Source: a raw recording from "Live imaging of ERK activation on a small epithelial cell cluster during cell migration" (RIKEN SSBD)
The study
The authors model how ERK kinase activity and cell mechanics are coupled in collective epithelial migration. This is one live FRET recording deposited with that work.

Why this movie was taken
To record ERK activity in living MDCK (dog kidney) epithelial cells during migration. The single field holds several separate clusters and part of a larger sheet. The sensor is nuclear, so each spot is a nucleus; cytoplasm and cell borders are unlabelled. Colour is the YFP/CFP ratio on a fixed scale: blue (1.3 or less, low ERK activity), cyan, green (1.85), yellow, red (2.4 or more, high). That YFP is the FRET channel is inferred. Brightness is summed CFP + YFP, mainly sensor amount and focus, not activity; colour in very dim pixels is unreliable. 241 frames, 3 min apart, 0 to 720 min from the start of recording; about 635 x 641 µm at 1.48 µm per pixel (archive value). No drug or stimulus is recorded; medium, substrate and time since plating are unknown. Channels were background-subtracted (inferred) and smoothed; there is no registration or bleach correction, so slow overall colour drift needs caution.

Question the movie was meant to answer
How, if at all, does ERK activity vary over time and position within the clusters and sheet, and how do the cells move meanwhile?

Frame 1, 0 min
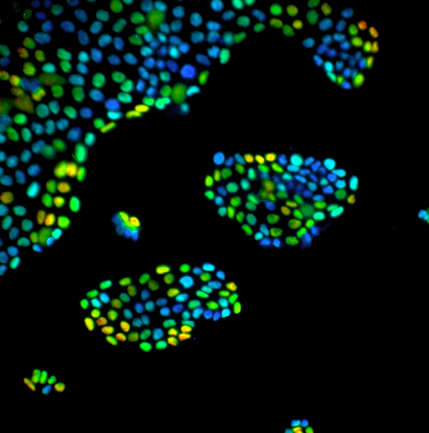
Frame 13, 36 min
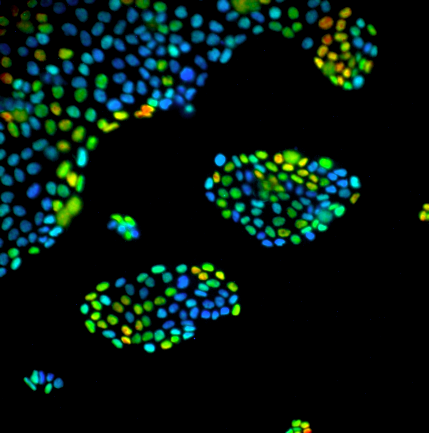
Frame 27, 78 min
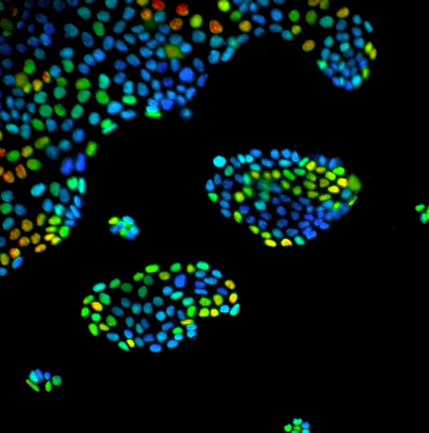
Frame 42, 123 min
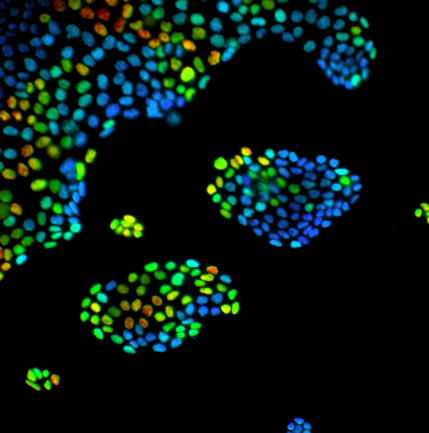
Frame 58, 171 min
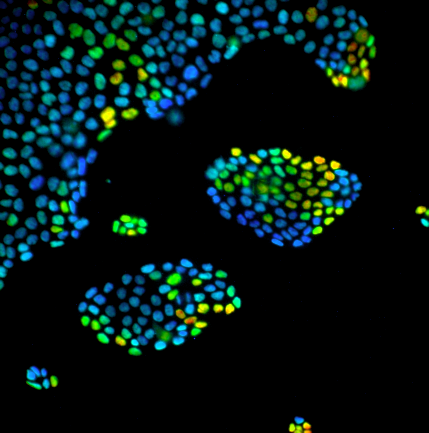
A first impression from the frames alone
Cells circulate inside island outlines that do not turn with them. Earlier notes track the island nuclei turning counterclockwise by about 60-80° in twelve hours. In the contact sheets the upper island's point faces the same way at 0, 225, 450 and 720 min. The lower island's long axis also turns far less than its nuclei. This is therefore not rigid rotation: cells stream round a nearly stationary boundary and must bend, shear or exchange neighbours as they pass the tip. Inference: the boundary could be held by deposited matrix, a substrate feature or a supracellular cable. A fixed tip would give each passing cell a repeatable deformation that could shape ERK timing. The earlier summary described the islands simply as rotating.

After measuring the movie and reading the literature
Cells circulate inside cell islands whose outlines stay put
In two of two large elongated islands of kidney epithelial cells, the nuclei stream round by about 55-60 degrees in twelve hours while the outline drawn from the nuclei keeps pointing the same way, so these islands are not turning like solid discs; what holds the edge is unknown.

What pins the edge cannot be tested here: only nuclei are labelled, there is one recording, and the proposed tie between outline and ERK timing came out against. What can be seen is the motion.

In 2 of 2 large MDCK islands, all rim nuclei followed for 12 h advance counterclockwise (24 of 24; 15 of 15), with an overall turn of 54 and 61 deg, while the outlines turn by about 2 deg at most. First and last outlines overlap 0.88 and 0.80 unrotated, 0.62 and 0.51 if turned with the nuclei. The measure recovers imposed turns of 54 and 61 deg. Rim nuclei slide at 8-10 um/h with almost no net motion across the edge, staying closer to it than rigid turning would allow. This requires internal shear: 31-40 um of movement remains after the best rigid fit, and about half of interior neighbour pairs are lost.

Limits are real. Zone fits show the rim ahead at 12 h, but in the upper island the interior led for about 4 h, and per-track medians in the lower island show no rim lead. Slowing at the tip appears in one island only. Outlines creep, grow and round up, and a small cluster reorients. A strict adhesive template therefore fits poorly; a contractile smooth edge, a matrix footprint and slow relaxation remain open.

The outline is the envelope of nuclei in a single projected, smoothed, rendered view, so the true cell border and any protrusions are unseen. Smoothing and projection would not make nuclei advance under a fixed envelope: a bright speck is stable, mask settings agree, and untracked kymographs show the flow. ERK comes from display colour clipped at 1.3 and 2.4, which can distort amplitude and onset.

ERK onsets are not concentrated along the perimeter; an added tip effect of 0.2 is detected in both islands, 0.1 only in the lower. Rim activity tends to travel clockwise, against the cells (0.74 and 0.68 of power, p 0.001 and 0.005), weakly in most lower-island windows. This matches the source authors' rule that cells move opposite to ERK waves; cause is untested.

Nearest opened paper: PMC7850623 reports tangential boundary motion and a boundary cable in MDCK colonies. PMC9943890 reports rotation of free T84 colonies but almost none in a 1.5:1 colony. The source text read does not describe this result, but its supplementary figure could not be seen. I judge it a real new case of a known kind.

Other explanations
1. RIGID ROTATION: predicts the outline turns 54 and 61 deg. Excluded by angle, overlap and positive control. <2%.
2. ARTEFACT: drift, threshold, tracking swaps. One bright speck stays within about 3 px (frame indices 60-220; gone by 240), three mask settings agree, and tracking-free kymographs show the flow. <3%.
3. ADHESIVE PATCH OR SUBSTRATE FEATURE: FOR: static edges; the sheet edge also moves only about 3-4 um on average to frame index 180. AGAINST: edges creep outward, the small cluster reshapes, nuclei enter bare area at lower left late. About 15%.
4. DEPOSITED-MATRIX FOOTPRINT: MDCK cells leave attractive footprints (PMC8257581). Fits persistence with slow creep; not tested. About 20%.
5. SLOW EDGE RELAXATION without special pinning: fits the falling aspect ratio; overlaps with the cable. About 20%.
6. UNLABELLED CELLS in the dark area: gap pixels are clipped to 0, so this cannot be excluded. About 5%; untested.
7. SAME TIP RE-FORMED BY DIFFERENT PROTRUSIONS (the first reader's refuter): cytoplasm is unlabelled, so protrusions cannot be seen; the tip position is continuous in time at nuclear resolution, but this is not excluded.

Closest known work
NEAREST, OPENED: PMC7850623 (Comelles 2021, by keyword): MDCK colonies, boundary cells move radially or tangentially, an actomyosin cable sets the boundary, peripheral cells said to rotate when it is intact (citing Doxzen 2013, not opened). Same: cell type, tangential rim motion, quiet edge. Differs: initially circular colonies, boundary tracks over 2 h; no elongated outline held for 12 h and no ERK in the passages read.
PMC9943890 (Ascione 2023, opened): free T84 colonies rotate disc-like, faster tangential rim, little radial motion; an aspect-0.65 (about 1.5:1) colony had almost no coordinated rotation. Differs: here 1.6:1 and 2.0:1 MDCK islands circulate.
PMC4686989 (by keyword): model, imposed circular or ring boundary, solid to fluid rotation.
PMC8257581 (by keyword): MDCK footprints; candidate mechanism.
PMC8548211 (by keyword): ERK waves in migrating MDCK sheets; no rotation hit.
PMC12782426 (by keyword): no hit on rotating islands.
LEFT AS NEW, as far as searched: a non-circular outline holding direction for 12 h during circulation, and rim ERK travelling the opposite way.

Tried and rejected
Tip-locked ERK timing: not found, with injected controls. Rigid rotation: rejected. Completely frozen template: rejected. 'The rim always leads': narrowed, since it fails in the upper island's first 4 h and in the lower island's per-track medians. General tip slowing: 1 of 2, not claimed. Cell-fixed ERK level: split-half r 0.60 (n=24) upper, 0.03 (n=12) lower, not claimed. The first wave null (shuffled positions) removed spatial correlation and was replaced. Unlabelled cells: background clipped to zero, uninformative; an earlier remark about drifting specks is withdrawn. The last sheet-edge value (15 um) was set aside as possibly confounded by objects joining the mask. The last literature search was refused, quota spent, so prior-work search is incomplete.

